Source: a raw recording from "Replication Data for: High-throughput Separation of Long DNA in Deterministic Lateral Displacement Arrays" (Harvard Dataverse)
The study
The authors push purified, dye-stained DNA by pressure through PDMS micropillar arrays whose rows are slightly shifted, a design that can move larger objects sideways while smaller ones follow the flow. They vary DNA length, concentration, flow speed and array geometry. There are no cells or enzymes.

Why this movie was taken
It is one of a set comparing two devices at several pressures. This is device 2 (pillar pitch about 12 µm, row shift 1/20) at a listed 100 mbar, mean speed about 870 µm/s (inferred). Phage T4 DNA (166 kbp, 2.3 µg/mL, 0.9x TE buffer) enters along one side beside DNA-free buffer; the view is the array outlet. Grey is widefield fluorescence of a YOYO dye on DNA; pillars are unstained. Flow runs bottom to top (inferred). 40x, about 0.4 µm/pixel (inferred), field about 205 µm. 220 consecutive frames, 51.7 ms apart (50 ms exposure), from 54.28 to 65.61 s of a 120 s recording; flow start unknown. DNA travels several pillar pitches per frame, so moving molecules are blurred and apparent pattern motion can be aliased. Contrast is fixed, with light smoothing.

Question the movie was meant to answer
Where across the channel width does T4 DNA leave this array at this flow speed?

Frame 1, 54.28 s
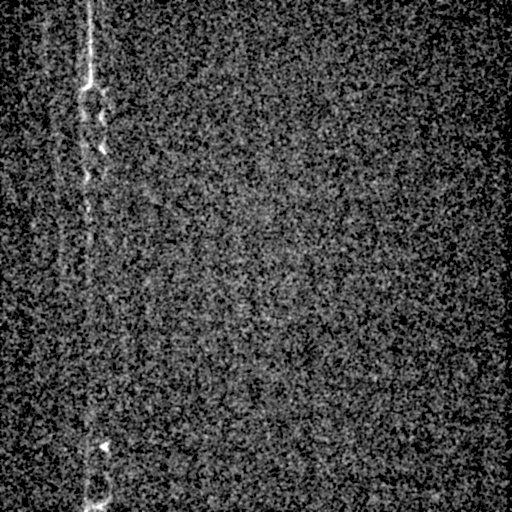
The system is a physical sorter for long DNA: dye-stained phage T4 genomes, purified and free of cells and enzymes, are carried by pressure-driven buffer through rows of unstained pillars. Each 166 kbp molecule has a contour length of tens of micrometres but relaxes at rest into a coil a few micrometres across. In such arrays, small objects follow the flow around pillars, while objects above a critical size are bumped sideways at every row. DNA is soft, so strong flow can stretch it and change its effective size. The movie asks where T4 leaves at this speed.

At 54.28 s the few molecules in view occupy one narrow track, about 35 µm in from the left edge of the field; the remaining width shows no DNA above noise. Both scalloped side walls of the channel lie within the field, roughly 190 µm apart, so this track runs close to one wall, only two or three pillar columns in. Within the array, DNA signal repeats about every 12 µm, matching the pillar pitch, and flanks a pillar column on both sides, probably brightest where molecules slow or overlap. Past the last pillar row, the paths merge into a straight line inside one of the slots between long outlet walls, as expected in laminar flow; motion blur prevents reading its length as stretching. A very faint second track runs in the neighbouring gap to the left. One frame cannot show whether this lane reflects displacement, or whether any bright spot is DNA snagged on a pillar.

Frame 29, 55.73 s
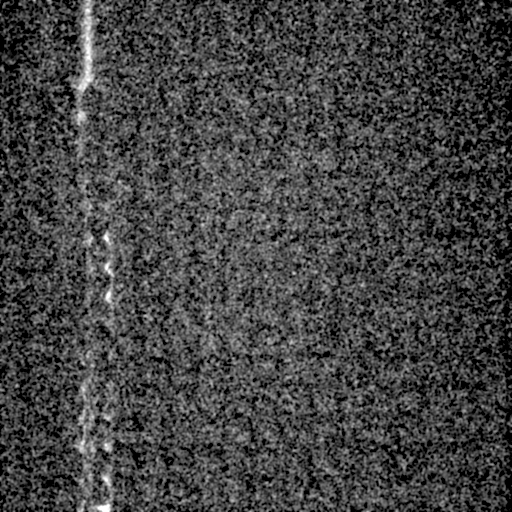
T4 DNA keeps leaving the array in the same narrow lane, although the molecules themselves have been replaced. At about 870 µm/s the flow covers roughly 1.3 mm in this interval, about six field lengths, yet the main exit line stays near 36 µm. Occupancy is intermittent and takes several forms. At 55.26 and 55.47 s DNA runs mainly along one side of a pillar column; at 54.28 and 55.73 s it marks both flanks of that column; and at 54.75 s it marks the two edges of a single gap instead. One exposure later, at 54.80 s, DNA leaves by two parallel lines in the same outlet slot, near 31 µm along the slot's side wall and near 36 µm in its middle. Paired paths could be several molecules, or one long molecule draped across the gap or around pillars; blur hides which.

Most bright spots come and go at pillar-row spacing, which favours brief slowing or repeated passage over lasting snags. Over the last six or so rows the path leans leftward by roughly 1 in 20. The pillar columns on this side splay outward by the same amount there, while columns near the opposite wall splay the other way, so the DNA is simply following the widening array and the lean is no sign of bumping. A few molecules also appeared transiently in the track to the left.

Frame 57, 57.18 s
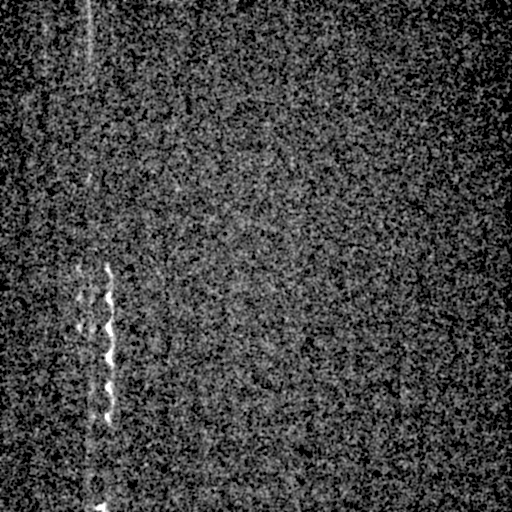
T4 DNA still leaves mainly near 36 µm, but at 55.94 s three exits carry bright DNA at once. From 55.78 s three signals travel side by side in the 25, 32 and 43 µm lanes, each advancing about 45-60 µm per frame; the first two leave near 18 and 31 µm, on either side of one outlet wall, while the third rounds the last pillar to feed 36 µm. Separate arrivals follow, with weak stretches such as 56.82 s between them. At 57.18 s a wavy streak about 60 µm long follows the right flank of one pillar column. It is probably one genome smeared over the exposure: 50 ms at the mean speed gives about 43 µm, and local speed-up or stretching could supply the rest. Its row-spaced bright nodes fit slowing once per row.

DNA also meets pillars head-on, in the most upstream rows in view. At 56.45 s a signal curves around a pillar's upstream face and joins both flanks, suggesting transient hooking. At 56.92 s a compact spot sits near 29 µm; from 56.97 s a spot advances only about one pillar row per frame, roughly 240 µm/s, so this DNA is probably slowed by pillar contact rather than held. A spot at the upstream limit of view recurs in most frames but changes brightness from frame to frame, as expected for a slow zone that successive molecules keep filling.

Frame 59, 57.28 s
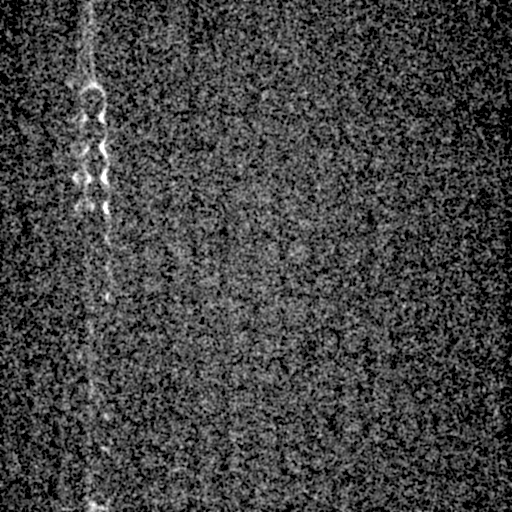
The bright DNA signal from 57.18 s can now be followed to the exit, confirming upward flow. Its front advances about 36 µm per frame, roughly 700 µm/s, close to the inferred mean speed. Because a compact coil would leave streaks that abut, the clear overlap of successive streaks implies that this DNA itself spans some 25-30 µm. That favours a stretched genome, or several in file, over the local speed-up I suggested. A faint tail now lags behind, perhaps a trailing end drawn out by pillar contact, or another molecule.

Fainter DNA in the lane to the left advances alongside. Over the last rows the main path again leans left by roughly 1 in 20-25, as the pillar columns themselves do there, so the DNA stays in its own gap without crossing columns. DNA then curls around the last pillar's downstream face, where both flank paths merge into the exit line near 36 µm.

Signal also persists at the upstream limit over these three frames, about 0.1 s. That is too short to separate a brief snag from successive arrivals in a slow zone.

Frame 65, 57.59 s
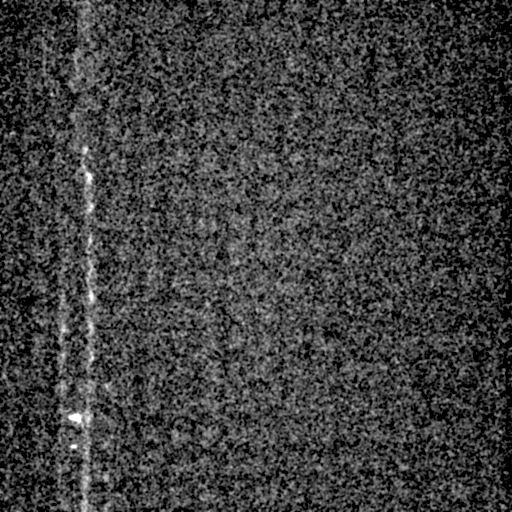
T4 DNA here alternates between fast transit and brief holding on pillars. Around 57.44 s a bright file, roughly 160 µm long, ran through the middle of a gap between pillar columns; its rear then left at about 60 µm per frame, or 1.2 mm/s, faster than DNA hugging pillar flanks, as expected if flow peaks mid-gap. Even after allowing for blur, that is longer than one genome's contour (about 56 µm unstained), so several molecules probably travelled together.

Meanwhile, DNA stayed at one pillar row from 57.33 to 57.54 s while free molecules in that stream would have crossed over 200 µm. Its two bright spots sat a pillar pitch apart, probably at slow zones on neighbouring pillars, with arms pulled into the gap. By 57.59 s bright DNA sits one row downstream, suggesting slip and recapture, with fainter DNA passing both flanks.

The upstream-limit clump is now gone, so any retention there was temporary. The main path drifts slightly right, then left, exactly as the pillar columns do, so the DNA keeps to one gap. It crosses no column over these rows, but a zigzagging molecule would cross only about one in 20 rows, more than the field shows. The main exit remains near 36 µm.

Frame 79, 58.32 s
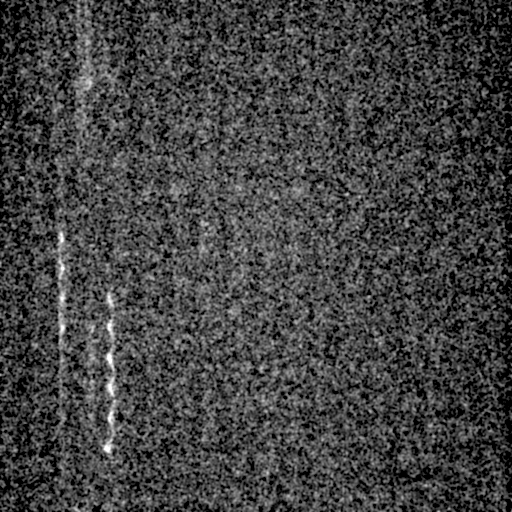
T4 DNA now spreads over several pillar gaps, and contact with pillars helps set the spread. At 57.85 s bright DNA sits at neighbouring pillars in one row. The two signals then advance side by side by only about one row per frame, roughly 240 µm/s, and speed up downstream; by 58.16 s DNA leaves brightly near 31 µm while more rounds the last pillar toward 36 µm. These were probably slowed but moving molecules.

Other DNA wraps a pillar near 29 µm from about 58.11 to 58.21 s, outlining almost all of it, as expected if a molecule is draped around the pillar with the flow pulling both arms. At 58.26 s a thin strand runs from that spot down the lane at 25 µm, and by 58.32 s bright DNA moves along this lane, probably the same molecule set free.

At 58.32 s a second bright molecule, or small file, moves about 44 µm from the left edge, leaving the usual 36 µm lane between them nearly empty. It spans about 64 µm, so after roughly 36-43 µm of motion blur it still implies 20-30 µm of extended DNA.

The 18 µm exit is not merely sparse: at 57.69 s it was comparably bright to the 36 µm exit, and it brightened again at 57.90 s, each time fading within a frame or two. The 36 µm exit still dominates.

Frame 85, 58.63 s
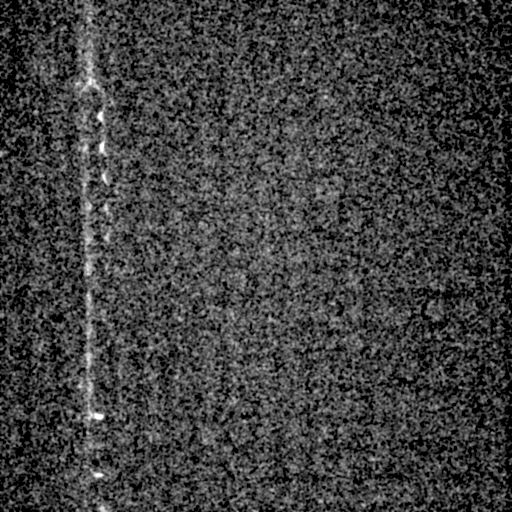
Where the 44 µm lane leaves is now clear: T4 DNA from it rounds the last pillar at 58.42 s and joins the 36 µm exit, which brightens at 58.47 s. The molecule in the 25 µm lane leans left over the final rows and leaves near 18 µm at 58.42 s. Both end about 7-8 µm further left, but the pillar columns here splay left by several micrometres, and the outlet walls then steer each stream to one side of a wall or into the middle of a slot. The shift therefore reflects the geometry of the outlet and is no evidence of bumping.

The 44 µm molecule first advanced about 48 µm per frame, so subtracting blur leaves nearer 15 µm of extended DNA than my earlier 20-30 µm. A following signal wrapped a pillar's upstream face at 58.47 s, then moved only about 25-35 µm per frame, so pillar contact may have slowed it.

At 58.63 s compact spots two rows apart remain where they were at 58.57 s, although free DNA would have moved several rows. They may be hooked molecules, or new arrivals in the same slow zones. A thin line leading downstream from one could be its stretched arm or passing DNA.

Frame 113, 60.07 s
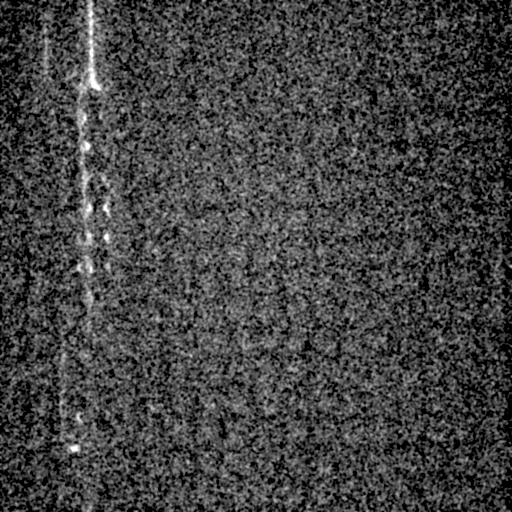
T4 DNA crosses the outlet in bursts separated by weak intervals, such as 59.09 s, so exit brightness tracks the arrival of molecules; the 36 µm exit dims then but never goes dark, so a faint trickle persists. At 59.61 s a beaded file about 95 µm long fills the 44 µm lane. Less motion blur, it is about one nearly stretched genome, or several molecules in file.

The outlet walls themselves now catch DNA. From 59.20 to 59.35 s a compact signal drifts along the blunt upstream end of the wall between the first two outlet slots, then slips round its left side and leaves slowly near 18 µm. A second one pauses there from 59.45 s and goes right, to 31 µm, by 59.56 s. A molecule meeting this dividing point can thus take either exit, and it crawls where flow stagnates.

The spots held at 58.63 s soon clear. At 60.07 s a compact spot sits on a pillar between the 25 and 36 µm lanes, with a faint line running about 45 µm downstream from near it: possibly a hooked genome's drawn-out arm, or passing DNA.

The 36 µm exit now receives DNA from both flanks of the last pillar, with the left path turning right and the right path turning left. Such convergence is steering by the outlet slot. The 18 µm exit also carries faint DNA at 60.07 s, as a minority path.

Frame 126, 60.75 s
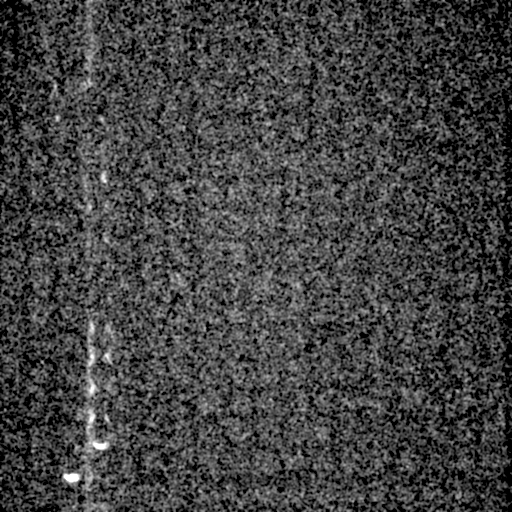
T4 DNA meets pillars head-on in this interval, and at 60.75 s one signal has a clear hairpin form. A bright cup hugs a pillar's upstream face near 40 µm, with beaded DNA trailing along both flanks, as expected when flow drapes a flexible molecule and pulls both arms downstream. The left arm spans about 50 µm and the right is fainter and patchy. Together they approach or exceed one genome's contour, so several molecules, or passing DNA overlapping the hook, are likely. One exposure earlier DNA ringed a pillar one row upstream, so the cup may have slipped forward by a row. A second cup sits one row upstream near 28 µm. Similar wraps come and go on these rows from 60.28 s, which suggests repeated brief capture rather than permanent clogging. They stay within the few most upstream rows in view; further downstream DNA keeps to its gap.

The spot seen at 60.07 s is still there at 60.13 s, gone by 60.18 s. The faint line meanwhile advances about 55 µm per frame, just over 1 mm/s, along the left lane, passes the last pillar near 22 µm and leaves near 18 µm by 60.23 s. It was therefore passing or newly released DNA, no longer tethered to the spot. The 36 µm exit still dominates, in pulses.

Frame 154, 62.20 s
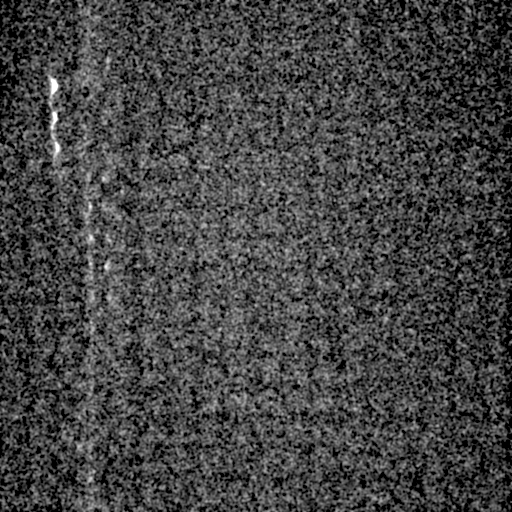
T4 DNA is again passing in pulses, and side exits carry some bright ones. The cup seen near 28 µm at 60.75 s now plays out: at 60.80 s a hooked strand reaches from it into the left lane, at 60.85 and 60.90 s a streak runs down that lane, and by 60.95-61.01 s DNA leaves near 18 µm. The release and exit follow in consecutive exposures, so they probably belong to one molecule. At 61.37 s another signal leaves near 31 µm, after travelling along the 31-32 µm lane at roughly 700-800 µm/s.

At 62.04 s DNA again cups a pillar near 28 µm with an arm in the left lane; a streak then runs down this lane, and at 62.20 s a bright signal at 22 µm has just reached the last pillar row. Its 32-40 µm length is no more than mean-speed blur, and it has shortened from about 70 µm as its rear slowed, so a compact coil would fit. It leans left about 1 in 20, as the pillar columns do here, so it is keeping to its gap.

Upstream, the hairpin's pillar row carries DNA again at 61.01 and 61.21 s but is clear by 61.47 s, favouring repeated brief contact over clogging. Streaks at 61.01 and 61.47 s span only 25-28 µm, probably coils slowed by pillars. The 36 µm exit still dominates.

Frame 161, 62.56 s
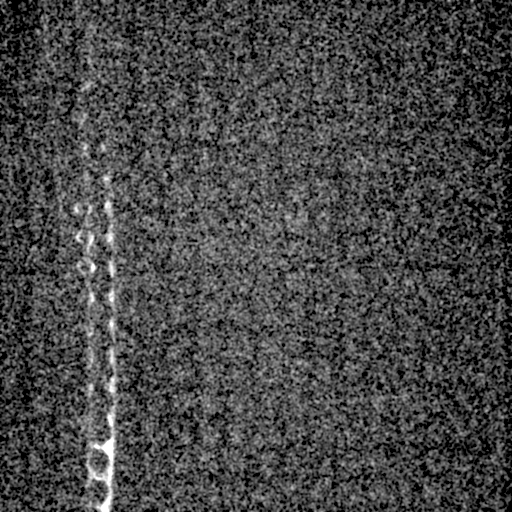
T4 DNA again comes through as a burst, and pillars near 40 µm hold part of it first. DNA appears between rows of that column from 62.35 s, and at 62.45 and 62.51 s bright bridges join its flanks. By 62.56 s it outlines a whole pillar, while free molecules would have crossed over 150 µm since 62.35 s. This suggests brief trapping or repeated arrivals in the slow zones between successive pillars.

A beaded file then fills the 45 µm lane for about 135 µm. Minus blur, roughly 90 µm remains, more than one genome's contour, so several molecules are likely. Its leading part may be DNA already faintly present in that lane at 62.51 s rather than an unusually fast front. The 36 µm lane carries DNA alongside.

The bright 22 µm molecule left near 18 µm at 62.25 s, hugging the side of an outlet wall. Its rear slowed from about 700 to 500 µm/s past the last pillar, as expected where flow widens and along a wall. The brightest exit was therefore the minority one, but faint DNA kept using 36 µm.

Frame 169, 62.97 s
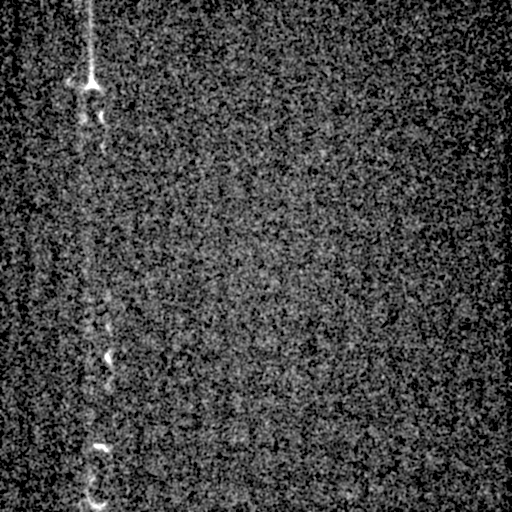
T4 DNA from the 45 µm lane now funnels into the dominant 36 µm exit. By 62.61 s the long file has split: DNA feeds the exit, while a separate beaded streak of about 57 µm follows a near-empty gap in that lane. This supports several molecules rather than one genome, and motion blur leaves the trailing streak only about 15 µm of extension. By 62.71 s DNA passes both flanks of the last pillar and merges into a bright line. Another burst follows: its rear advances about 37 µm from 62.92 to 62.97 s, near 700 µm/s, as the exit brightens again. No comparably bright DNA uses the 18 µm exit, so that route remains secondary.

Upstream, bridges and cups recur on the 40 µm column but shift between rows, favouring repeated brief contacts over clogging. Between 62.92 and 62.97 s one compact spot shifts only one row, about 12 µm, suggesting pillar-slowed DNA, although a new arrival could look the same.

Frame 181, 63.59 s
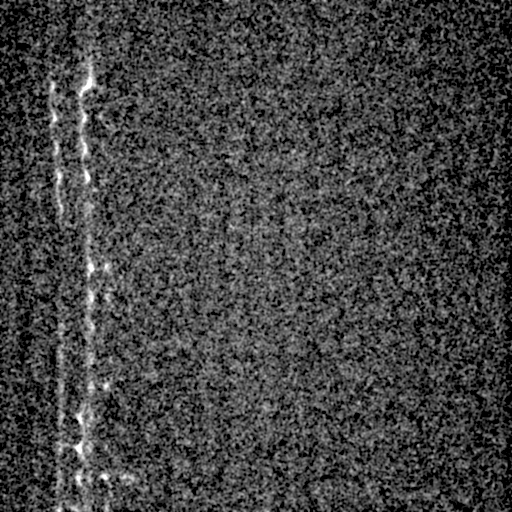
T4 DNA still leaves mainly at 36 µm, but the intermediate path near 30-31 µm reopens: bright DNA curves out there at 63.28 s, and a second signal follows from 63.39 to 63.44 s. This line hugs the side wall of the same outlet slot whose middle carries the 36 µm stream, so these two exits are neighbouring streamlines of one slot, while 18 µm lies beyond the wall.

Upstream, DNA arcs around or rings the same pillar near 40 µm at 62.97 s and in every exposure from 63.13 to 63.49 s, then clears it by 63.54 s. Free molecules would cross the whole field in that time, so holding for a few tenths of a second, or repeated arrivals at that pillar, is likely.

By 63.59 s DNA in the left lane nears the last row. It can be followed from upstream at 63.49 s through 63.54 s, moving at about 1.1 mm/s, and blur alone explains most of its 53 µm length, compatible with a compact coil. Both main tracks stay straight or drift slightly right upstream, then lean left over the last rows. The pillar columns take the same course, so the tracks show DNA keeping to its gaps and cannot tell bumping from zigzag motion over so few rows.

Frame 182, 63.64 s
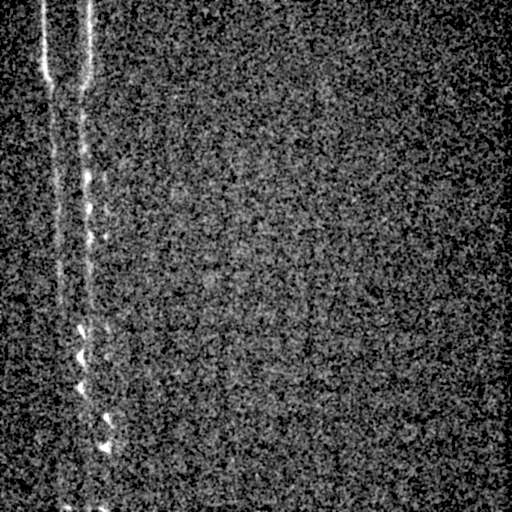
Two T4 DNA signals left together by 63.64 s, through exits near 18 and 36 µm at comparable brightness, so the left route can briefly match the main one. The left signal's bright head begins about where its previous streak ended, as expected for a compact coil smeared by roughly 50 µm of travel, about 1 mm/s. Fainter DNA follows it through the left lane for more than 80 µm; a separate faint file already lay upstream there at 63.59 s, so several molecules probably travel together. Past the last pillars the left path turns left and the right path turns right, because an outlet wall divides the stream between them. Bumping would push both the same way.

Upstream, bright DNA near 32 µm occupies three successive rows, just downstream of the rows it marked at 63.59 s. One compact coil moving about 2-3 rows per frame (500-700 µm/s) and slowing between pillars could produce this sequence, as could several molecules. Another signal near 43 µm may be doing the same. Some row-spaced spots I earlier read as holding may therefore have been slowed but moving DNA. The spots' slant recurs at every row where DNA skirts a pillar, so it shows streamlines curving between pillars and no net sideways motion.

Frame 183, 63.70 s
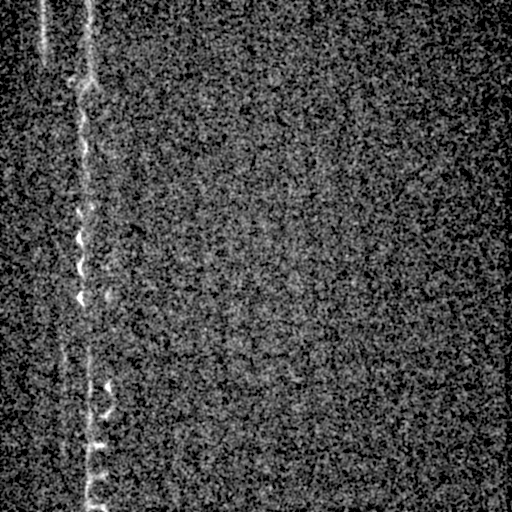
One slowed T4 DNA signal can now be followed: three bright spots near 32 µm have moved exactly three pillar rows downstream, about 36 µm or 700 µm/s. They again occupy three rows just beyond those marked before, supporting the moving-coil explanation over lasting hooking. The signal barely shifts sideways and stays beside the same pillar column, which itself runs nearly straight here. A bumped molecule would also stay beside its column, so this straightness does not tell bumping from following the flow.

Near 40 µm, by contrast, DNA advances only about one row, if it is the same material. DNA now bridges successive pillar gaps into a line along the 36 µm lane, probably with part in slow zones and arms drawn into faster flow; several molecules could look the same.

The left signal's tail has moved about 98 µm, nearing 1.9 mm/s if continuous. That is faster than other DNA in view, so the tail was more likely several separate molecules than one. The 36 µm exit persists, fed around its last pillar.

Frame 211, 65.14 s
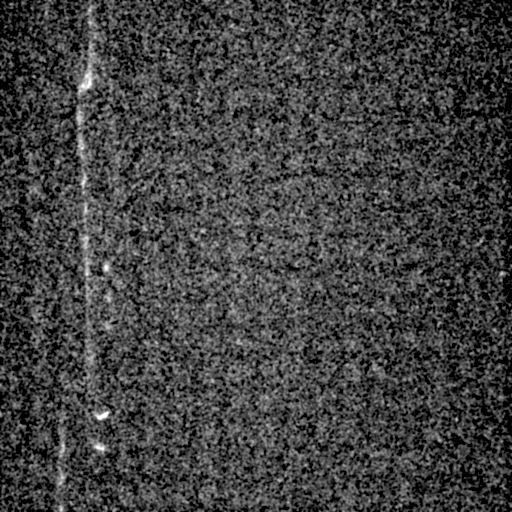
T4 DNA keeps leaving in pulses, mainly at 36 µm, while side routes switch on only briefly. Bright signals exit near 31 µm at 63.80 and 64.42 s, showing that the intermediate path recurs. At 64.58 s a beaded file more than 110 µm long fills the 43 µm lane; it then rounds the last pillar and brightens the 36 µm exit by 64.68 s, while three row-spaced spots upstream mark more DNA behind it. No bright exit at 18 µm appears, though DNA enters the 25 µm lane at 65.14 s.

At 65.14 s the main track leans left from 36 to 32 µm over about eight rows, roughly 1 in 27, then swings back to 36 µm past the last pillar. The pillar columns splay left by a similar amount over these rows, so the DNA follows its gap and the outlet slot then recentres it. The lean therefore neither supports nor opposes bumping.

Bright DNA near 43 µm from 63.70 to 64.42 s is not held at one row: successive signals enter there and creep downstream, as between 64.27 and 64.42 s, when one moves roughly a row per frame, about 240 µm/s, before clearing. Two new cups one row apart at 65.14 s suggest fresh pillar contacts.

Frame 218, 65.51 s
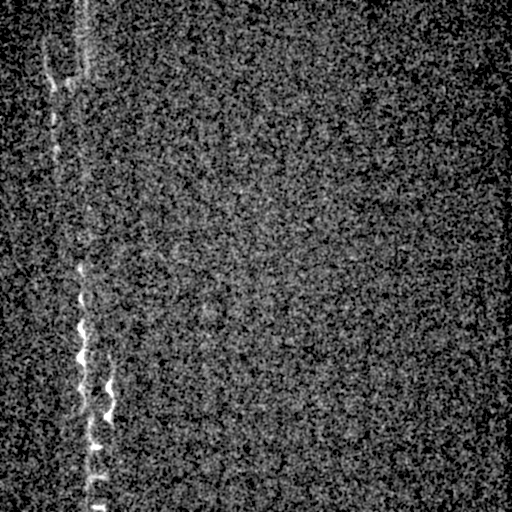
T4 DNA shows alternating slow and fast transit as three neighbouring exits carry it in turn. From 65.35 to 65.45 s, paired bright nodes near 32 µm advance one pillar row per frame, about 240 µm/s. Each new streak's rear node falls on the previous front node, as expected for a compact coil probably slowed by pillars. By 65.51 s its front has jumped about 45 µm, nearing the mean speed, while the streak's rear lies near the previous position. This fits release into faster flow; stretching or additional molecules could contribute. Neighbouring DNA near 43 µm follows similarly. The same slow creep in the most upstream rows in view, then speed-up, has been seen before.

The left molecule, at about 1 mm/s, leaves near 18 µm by 65.35 s. The previously minor 31 µm exit then carries the brightest DNA at 65.45 s. That signal was probably already near 31 µm at 65.25 s. It stayed in one pillar gap throughout, following the columns left over the last rows until the outlet wall turned it back to 31 µm, so its nearly unchanged position is not a test of bumping.

By 65.51 s, DNA marks exits near 18, 31 and 35 µm. T4 therefore leaves through a narrow band beside one side wall, with no clear DNA across the rest of the channel.

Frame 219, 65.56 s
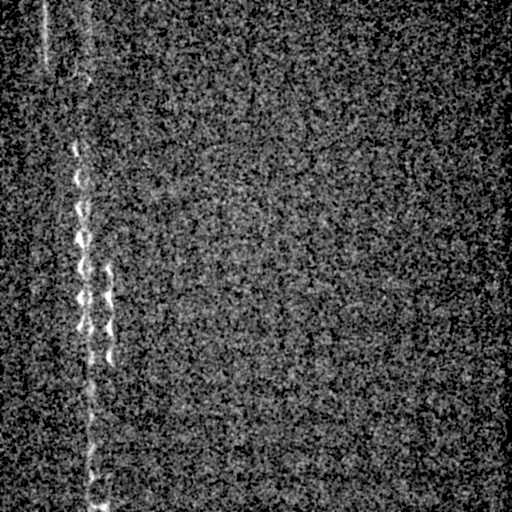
T4 DNA released from slow transit is now running at about the mean flow speed, and the two neighbouring lanes differ in form. Near 43 µm, the new streak begins about where the old one ended and has lengthened from 27 to 41 µm, as expected for a compact coil accelerating to roughly 800 µm/s, with no need for stretching. Near 32 µm, the front advances about 49 µm (950 µm/s) but the rear only about 32 µm, so successive streaks overlap by some 27 µm. That supports extended DNA or several molecules in file. Fainter DNA also runs along the opposite edge of the same pillar gap, perhaps later arrivals, since cups filled that path upstream.

The 43 µm signal barely shifts sideways, and the 32 µm path leans left by roughly 1 in 24. Each keeps beside its own pillar column, straight where the columns are straight and leaning where they splay, so neither crosses to a new gap.

At the outlet, a signal completes its exit near 18 µm while the 31 and 35 µm exits fade. Upstream, DNA still bridges one row: brief holding or new arrivals.

